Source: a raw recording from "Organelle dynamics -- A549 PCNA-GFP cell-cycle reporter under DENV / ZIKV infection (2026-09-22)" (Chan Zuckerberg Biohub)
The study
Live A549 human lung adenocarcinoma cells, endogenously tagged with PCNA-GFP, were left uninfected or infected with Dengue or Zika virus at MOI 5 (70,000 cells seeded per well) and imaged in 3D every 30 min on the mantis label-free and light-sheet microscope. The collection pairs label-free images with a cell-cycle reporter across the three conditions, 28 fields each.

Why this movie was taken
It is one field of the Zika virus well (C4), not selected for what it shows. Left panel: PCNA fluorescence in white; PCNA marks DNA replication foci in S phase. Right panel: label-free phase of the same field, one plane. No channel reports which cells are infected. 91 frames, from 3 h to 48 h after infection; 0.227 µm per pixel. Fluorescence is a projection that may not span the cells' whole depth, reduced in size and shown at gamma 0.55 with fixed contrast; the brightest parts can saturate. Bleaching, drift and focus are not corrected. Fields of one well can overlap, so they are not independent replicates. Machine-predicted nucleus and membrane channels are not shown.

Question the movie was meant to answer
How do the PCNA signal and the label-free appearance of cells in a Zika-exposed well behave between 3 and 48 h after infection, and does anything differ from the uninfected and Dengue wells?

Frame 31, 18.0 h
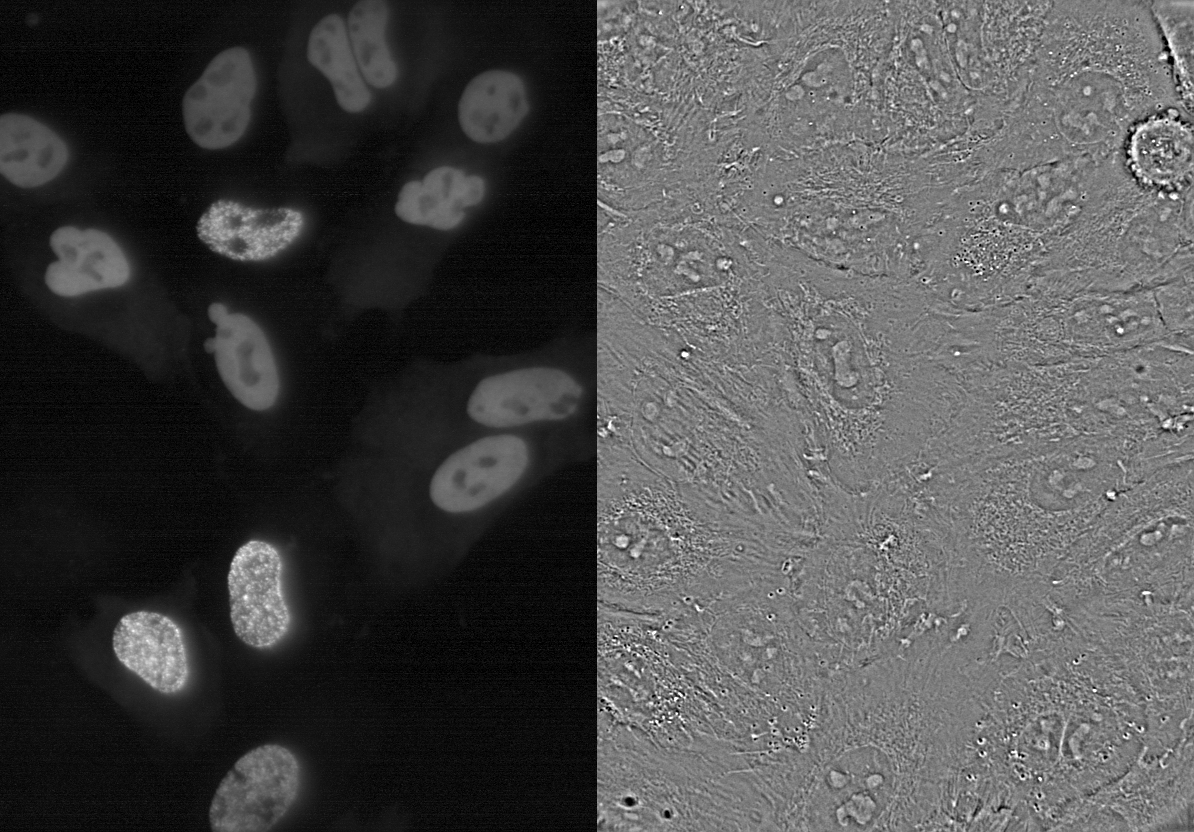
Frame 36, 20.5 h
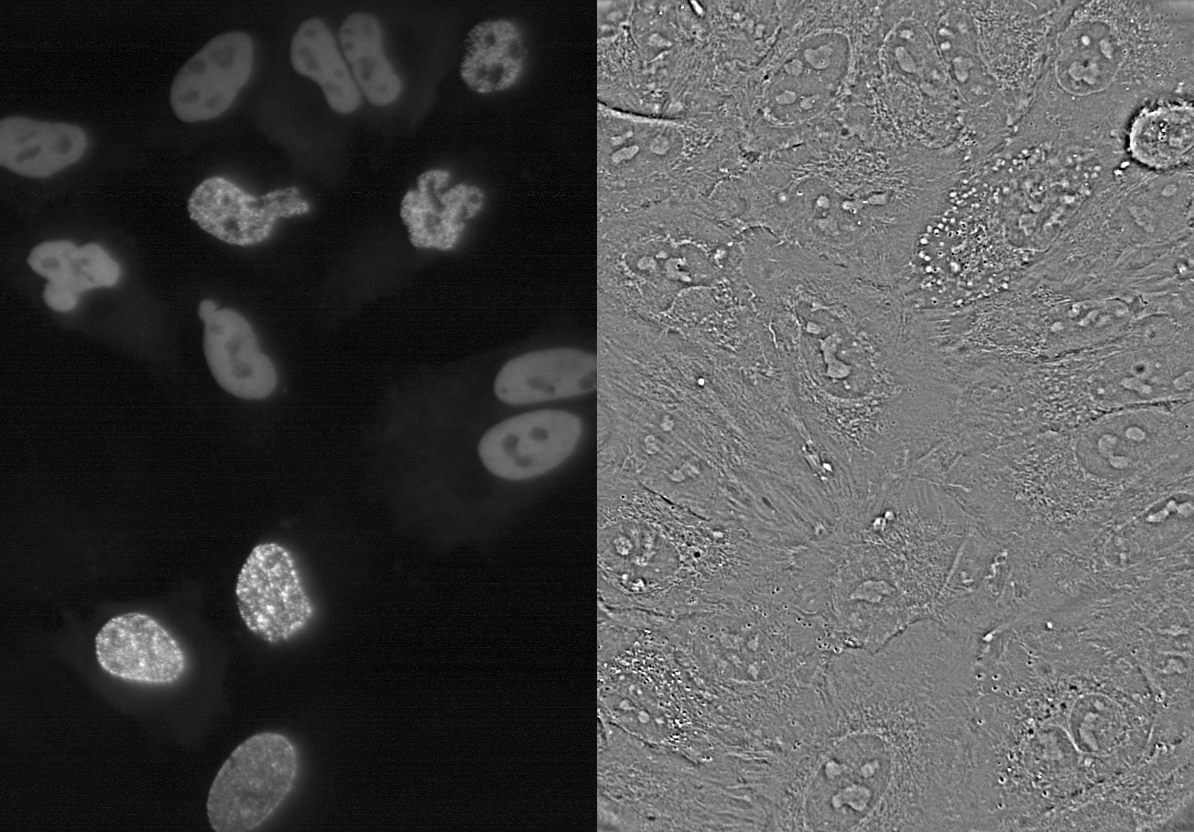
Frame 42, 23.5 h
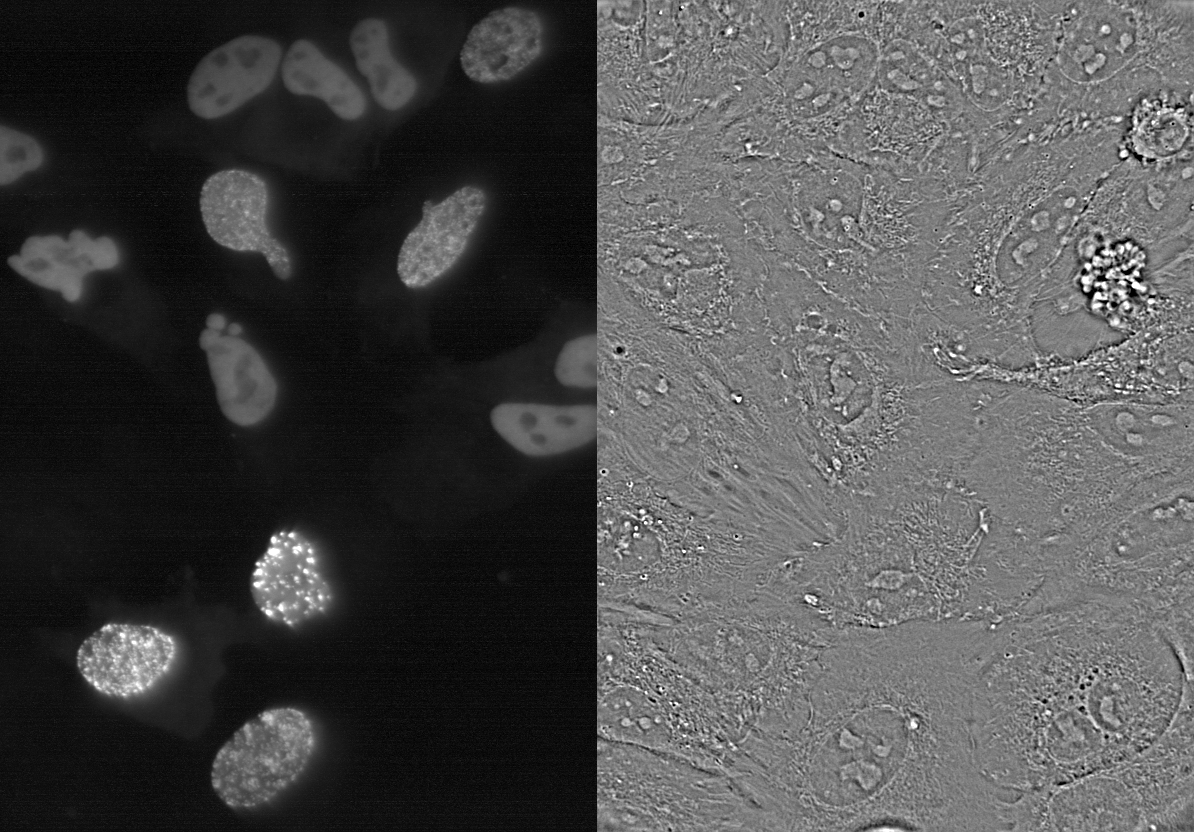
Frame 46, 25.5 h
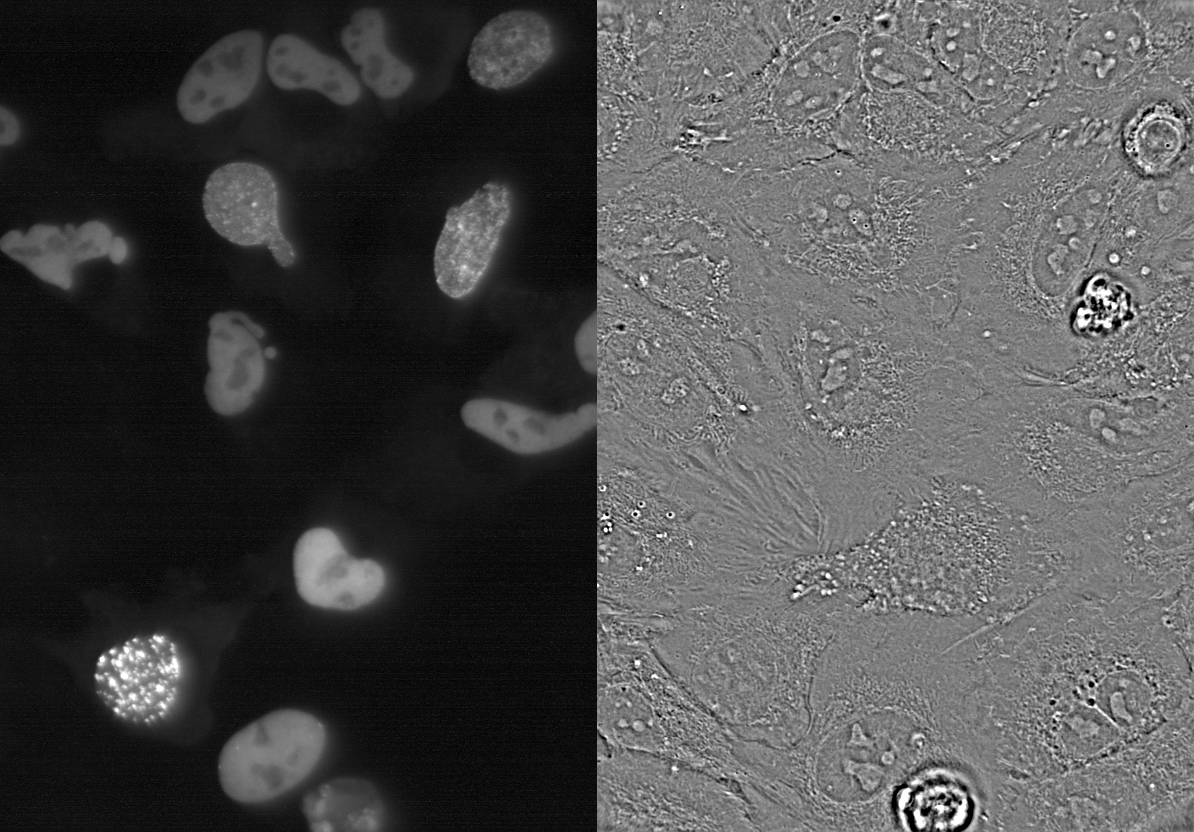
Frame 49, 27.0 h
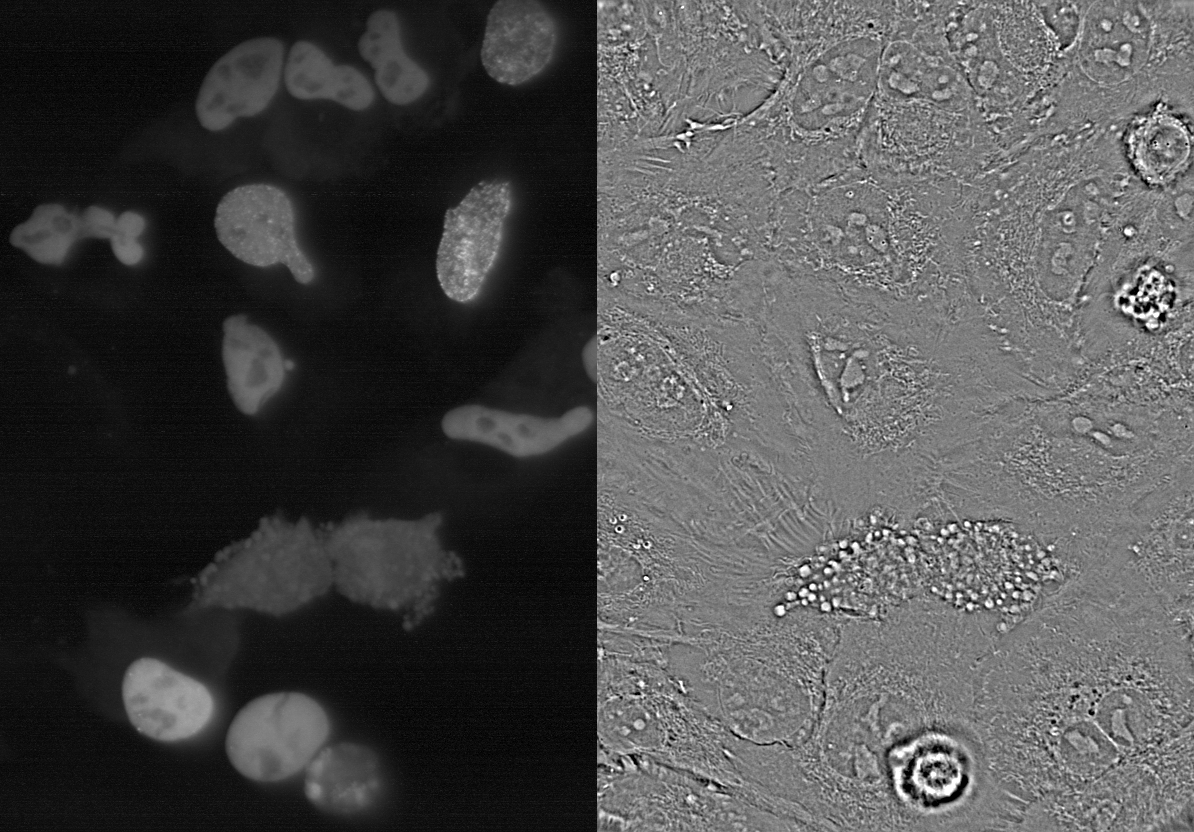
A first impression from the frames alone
One S phase fades out without a late stage while the nucleus lobulates. Seen: normal-looking foci appear at 16.5 h and a tail containing foci forms by 19.5 h. The foci weaken from about 23.5 h to a few spots over a diffuse pool and never become coarse and bright. The tail beads and the nucleus folds into a rosette that persists to 48 h with faint specks. Other followed nuclei pass through a coarse late stage. Inference: clamps may be unloaded prematurely, origins may stop firing, or forks may stall at low density. Nuclear deformation precedes the fading, so mechanical strain, DNA damage or viral stress could link them. Tracking back suggests it is a daughter of the 4 h division, and its probable sister never shows foci.

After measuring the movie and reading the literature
DNA copying spots fade without the late stage
In a Zika-exposed well, one nucleus began copying its DNA normally, then lost its PCNA replication spots over about ten hours without the bright late stage that normally ends copying; 3 of 15 S phases scored in infected wells ended this way and 0 of 14 in one uninfected well, a difference too small to blame on the virus.

Whether DNA synthesis really stopped cannot be tested here: there is no EdU, DNA stain, full stack or infection marker. What is seen is the PCNA pattern.

A cell copying its DNA shows PCNA as fine foci at first and as coarse, very bright foci just before it finishes. One nucleus in a Zika-exposed well starts this programme and does not end it. It is a daughter of a division at about 3.5-4 h. Fine foci switch on at 16.5 h, contrast peaks at 17 h (0.196) and falls to the non-replicating level by 29 h with no terminal rise. Four neighbours end S phase at 0.35-0.41, over twice their typical S contrast; here the ratio is 0.92. The nuclear edge stays sharp during the fade while a neighbour shows crisp coarse foci, so field-wide defocus or bleaching did not produce it; foci outside the projected depth remain possible, chiefly in the later rosette. The sister never shows foci.

Several measurements weigh against a simple stop. A completing neighbour passes through similarly weak contrast (0.115) before its late burst. Nuclear area grows 36%, and the small rise in PCNA is understated because a non-replicating neighbour dims by about 27% meanwhile. Much DNA may have been copied. Late specks are not shown to be replication sites.

The first reading also needs reordering: the tail precedes most of the fade, but the rosette follows it. Deformation is not sufficient, since lobed nuclei here and in another Zika field complete S.

One nucleus in another Zika field fades similarly, and one Dengue-well nucleus loses an early pattern abruptly. In total 3 of 15 scored ends in infected wells lack the late stage, against 0 of 14 in one uninfected well. That is not significant, less so without the selected index case (2 of 14). Two infected-well completers have weaker late peaks than any uninfected one, so the measure is graded.

The best account is an S phase that winds down before its late stage in a stressed cell. Mechanism and viral cause are untested; spontaneous arrest, perhaps from damage inherited by both sisters, is as likely.

The record reports nothing on this. Published live PCNA work describes the terminal spike in all S-phase cells and interrupted replication after Cdt2 depletion (PMC5364389). Zika-infected neural progenitors become multilobed and largely stop replicating by 24 h, attributed to failed mitosis (PMC9093132). What remains new is a live record of the fade without mitosis in an exposed lung-cell well: a new case of a known kind.

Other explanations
1) Replication continues at low fork density or with foci below detection (about 25%). For: gradual fade, area keeps growing, bleaching hides part of the PCNA rise, completer 42 passes a weak phase. Against: it falls to baseline and the specks are barely above non-replicating texture. Needs EdU.
2) Defocus, incomplete projection depth or bleaching (about 10%). Against: edge sharpness unchanged during the fade, and a sharp coarse neighbour at the same time. Softer focus after 33 h and missing depth remain.
3) Tracking swap (below 2%): continuous in checks.
Rival causes, if S phase did stop:
a) Spontaneous replication stress or p21-type arrest unrelated to virus (about 45%). For: the count difference is not significant, and the sister never enters S, which would fit damage inherited from the mother. Against: 0 of 14 uninfected ends.
b) Viral stress (about 40%): only infected wells so far, but infection of these cells is unknown.
c) Nuclear deformation (about 10%). For: tail precedes the fade. Against: neighbour 43 is strongly lobed (solidity 0.79 at 20.5 h) and completes S; a bilobed nucleus in Zika 0061 (track 6) completes it at frame 34.

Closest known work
Nearest for the PCNA behaviour: PMC5364389 (passages opened). A sharp terminal spike in focus strength is 'exhibited by all cells undergoing S-phase', which makes its absence unusual. Cdt2-depleted cells show PCNA foci alternating with p21, called suggestive of interrupted cycles of incomplete replication. Differs: depletion, no virus, cyclic.
Nearest for the virus: PMC9093132 (passages opened). Zika-infected human neural progenitors have abnormal nuclei from 12 hpi and DNA 'largely no longer replicating' at 24 hpi. Differs: fixed populations, attributed to mitotic catastrophe, multilobed nuclei not seen in its non-neural lines; here no mitosis lies between S entry and rosette.
What is left as new: a live single-nucleus record of foci fading before the late stage, without mitosis, in a flavivirus-exposed lung-cell well.
Abstract only: PMC8922273 (after CDK4/6 inhibition many cells fail to complete replication), PMC5133962 (Zika, p53 and genotoxic stress), PMC9606669 (Zika and double-strand breaks), PMC3447815 (normal early, mid and late PCNA patterns).

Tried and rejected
- Main tracks 7 and 10 also scored without a late peak but touch the frame edge; excluded.
- Main track 58: unstable segmentation that jumps between objects; excluded.
- Zika 0061 track 61: a dying cell late in the movie, not S phase (inferred); excluded.
- Zika 0205 edge nucleus (track 47): in S for at least 14.5 h without coarse foci, gone between frames 59 and 62; end not seen, not counted.
- Dengue 65 as a tracking break: the strip shows one continuous nucleus.
- Late specks as residual replication foci: the persistence test did not separate them from non-replicating texture.
- Lobulation as sufficient cause: lobed nuclei complete S.
- 'PCNA total is flat' as evidence of no replication: weakened, because a non-replicating neighbour loses about 27% over the same hours.
- Automatic areas of the rosette drop from split segmentation; local re-segmentation used for totals.

